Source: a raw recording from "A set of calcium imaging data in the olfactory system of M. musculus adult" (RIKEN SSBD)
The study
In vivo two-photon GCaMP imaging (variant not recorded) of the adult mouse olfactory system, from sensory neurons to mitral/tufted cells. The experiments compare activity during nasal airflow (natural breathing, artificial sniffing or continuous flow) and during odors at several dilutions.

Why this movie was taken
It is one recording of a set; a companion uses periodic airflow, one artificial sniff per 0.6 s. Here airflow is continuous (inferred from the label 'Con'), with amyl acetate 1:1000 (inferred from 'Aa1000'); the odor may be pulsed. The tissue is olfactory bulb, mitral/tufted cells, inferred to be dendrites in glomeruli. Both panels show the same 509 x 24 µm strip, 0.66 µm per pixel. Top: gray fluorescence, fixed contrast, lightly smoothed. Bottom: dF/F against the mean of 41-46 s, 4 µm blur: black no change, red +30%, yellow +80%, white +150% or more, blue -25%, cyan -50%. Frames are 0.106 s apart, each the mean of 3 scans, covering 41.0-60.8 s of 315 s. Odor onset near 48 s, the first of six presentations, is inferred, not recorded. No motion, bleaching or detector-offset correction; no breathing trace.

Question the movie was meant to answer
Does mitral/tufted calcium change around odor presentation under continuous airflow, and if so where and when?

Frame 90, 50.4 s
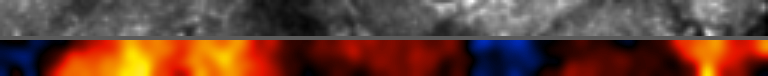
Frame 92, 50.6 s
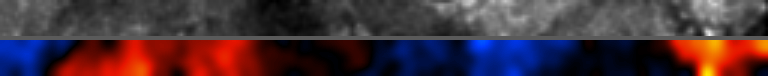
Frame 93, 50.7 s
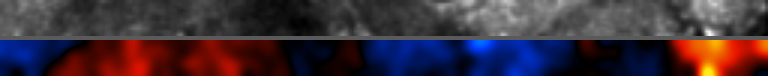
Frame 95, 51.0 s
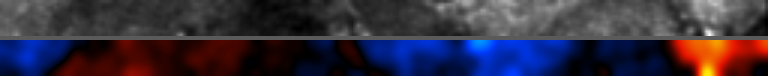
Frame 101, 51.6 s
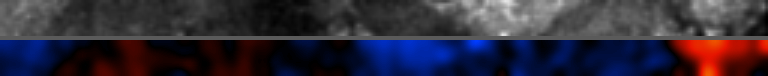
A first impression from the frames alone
One glomerulus stays excited, and rises slightly, while the others shut down. Frames: this tuft reaches about +45% near 49.7 s and eases to 30-35%. It climbs again to about +40% at 50.4 s, just as the far-end and brightest tufts fall to or below baseline. It then holds until about 51.2 s while those tufts and the late glomerulus are suppressed, and fades over 1-2 s. My notes treat this mainly as prolonged drive. The coincidence of its second rise with the collapse of its neighbors also allows disinhibition, with active glomeruli restraining it until they stop. Slow receptor input, tufted-cell plateau depolarization and slow calcium clearance are alternatives. Clearance alone cannot explain the second rise. A similarly prolonged response is noted in the companion.

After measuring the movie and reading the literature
One smell-processing cluster stays active after its neighbours stop
In one odor presentation in each of two recordings, apparently of the same spot in a mouse's smell centre, one cluster of nerve-cell branches stayed strongly active for about two seconds, roughly twice as long as its five neighbours or more; in one recording it also clearly dipped and recovered as they fell silent.

What could not be tested comes first: the cause. There is one odor presentation per movie, no breathing trace, no input imaging and no z-focus channel. Onset, neighbour offset and elapsed time therefore coincide.

What is seen is firm. Of six glomerular regions, one, at the right end, stays above half maximum for 2.0-2.1 s in both movies, against 0.42-0.85 s for the other five under continuous airflow and 0.74-1.06 s under periodic airflow after sniff removal. In the main movie it reached 50% dF/F, dipped to 31-33% at 50.0-50.2 s and recovered to 43% at 50.43 s. Four of five neighbours were then at or falling to values below baseline; the late left one stayed at +10%. The rise survives 16 window choices (z 3.4-4.6), but not in the foot (-0.9 to 2.3), and the right margin rises without having dipped. The clear dip and recovery is thus one event in one of two movies. The companion shows a small dip and an unstable rise, except at the right margin.

Processing is unlikely to have produced it. Averaging three scans and a 4 µm blur cannot make a two-second response in one glomerulus; there are no repeated frames and no lateral shift. Not subtracting the detector offset probably understates dF/F. The excerpt does limit the result to the first presentation. Leakage of 30% from the mid glomerulus would create the dip; weak signal in the dark corner argues against that without excluding it.

The mechanism is open. My first preference, a delayed copy of the neighbours' two peaks, failed: it hardly improves the fit over a simple envelope. A delayed negative signal shaped like the mid glomerulus improves it in both movies, from 0.915 to 0.972 and from 0.804 to 0.871. This favours some delayed inhibition or adaptation. It does not identify neighbours as the source, because mid peaks together with the tuft itself in the main movie, so the tuft's own feedback fits too. Against neighbour inhibition, all five neighbours have larger late peaks in the companion, where the dip is smaller. I put prolonged drive with local adaptation or fluctuation at 65% and release from neighbours at about 20%.

The nearest paper that I opened, PMC8059884, already reports glomerulus-specific increases that return slowly after odor offset, and PMC6597857 reports prolonged mitral/tufted excitation while judging disinhibition unlikely. The source paper was not found, so whether it plots this is unknown. What remains new is a dip and recovery in one presentation and a late right margin in two. Aligning the five unused presentations would decide whether it repeats.

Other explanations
1. Release from neighbour inhibition: about 20%. For: best descriptive fit of those tried, 2 of 2 movies, with mid delayed 0.2-0.4 s; the main-movie tuft is low while L, bright and R600 have their second peak, and zero/negative-lag correlations with them are negative. Against: in the companion all five neighbours have a larger late peak in raw brightness (1.2-1.8 times) but the tuft dip is much smaller, 3 against 12 points; mid itself has only one peak, so its delayed shape cannot be told from the tuft's own delayed feedback; many models were tried on two traces; onset, neighbour offset and elapsed time coincide.
2. Mixed compartments, early and late (sister cells): about 10% as the main account, may coexist. For: right margin rises late in 2 of 2 without a dip; foot shows no significant rise in 2 of 2. Against: left and middle parts both dip and recover in the main movie.
3. Slow calcium clearance alone: under 3%.
4. Focus shift, leakage or display artefact: about 2-3%; z-focus is not directly excluded.

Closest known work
Nearest: PMC8059884 (opened in passages). Same: glomerulus-specific prolonged increases returning slowly to baseline after odor offset, beside transient and biphasic ones; mitral/tufted calcium follows glutamate, with little evidence for lateral inhibition as the source of suppression. Differs: inhalation-driven or awake, glutamate signal, no passage seen describing a dip and recovery under continuous airflow.
PMC6597857 (opened in passages): mitral/tufted excitation often longer than 4 s after one inhalation; disinhibition judged unlikely. Differs: single inhalation.
PMC8578712 (opened in passages): direct sensory input as main determinant of inhalation-linked timing; but blocking multisynaptic excitation reduced adaptation in a subset, so local circuits can shape slow dynamics.
PMC3610170 (opened in passages): M/T signals need sniff records to interpret.
PMC11908152 (opened in passages): intra- and interglomerular inhibition, by concentration.
PMC6367436 (abstract opening only): strong lateral inhibition scarce, from a handful of glomeruli.
Left as new: only the dip and recovery in one presentation and the late right margin in two.

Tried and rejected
Delayed copy of neighbours: a 3-frame lag correlates at r 0.84-0.88 with L, R600 and bright, but adds at most 0.002 in R2 for these in the main movie once an envelope is fitted; rejected. Leakage: removing 0.1 of a neighbour keeps the dip; removing 0.3 of mid abolishes it and leaves a monotonic rise. The dark lower-right corner is weak, 1.7 units, which argues against such leakage but does not measure it at the tuft. Spatial control: no pixel left of x 666 passes z>3, but most of these were falling, so it is a weak control. Main-movie baseline rhythm: inconsistent 0.8-1.5 Hz peaks; not established. Companion tuft phase is earlier in the odor tail (0.105 against 0.264 s), about three cycles on a falling envelope; a lead only. Phase-correlation registration failed and was replaced. My earlier statement that the companion has no dip was too strong: raw tuft falls 57 to 45% at 49.79 s, in step with a sniff trough.

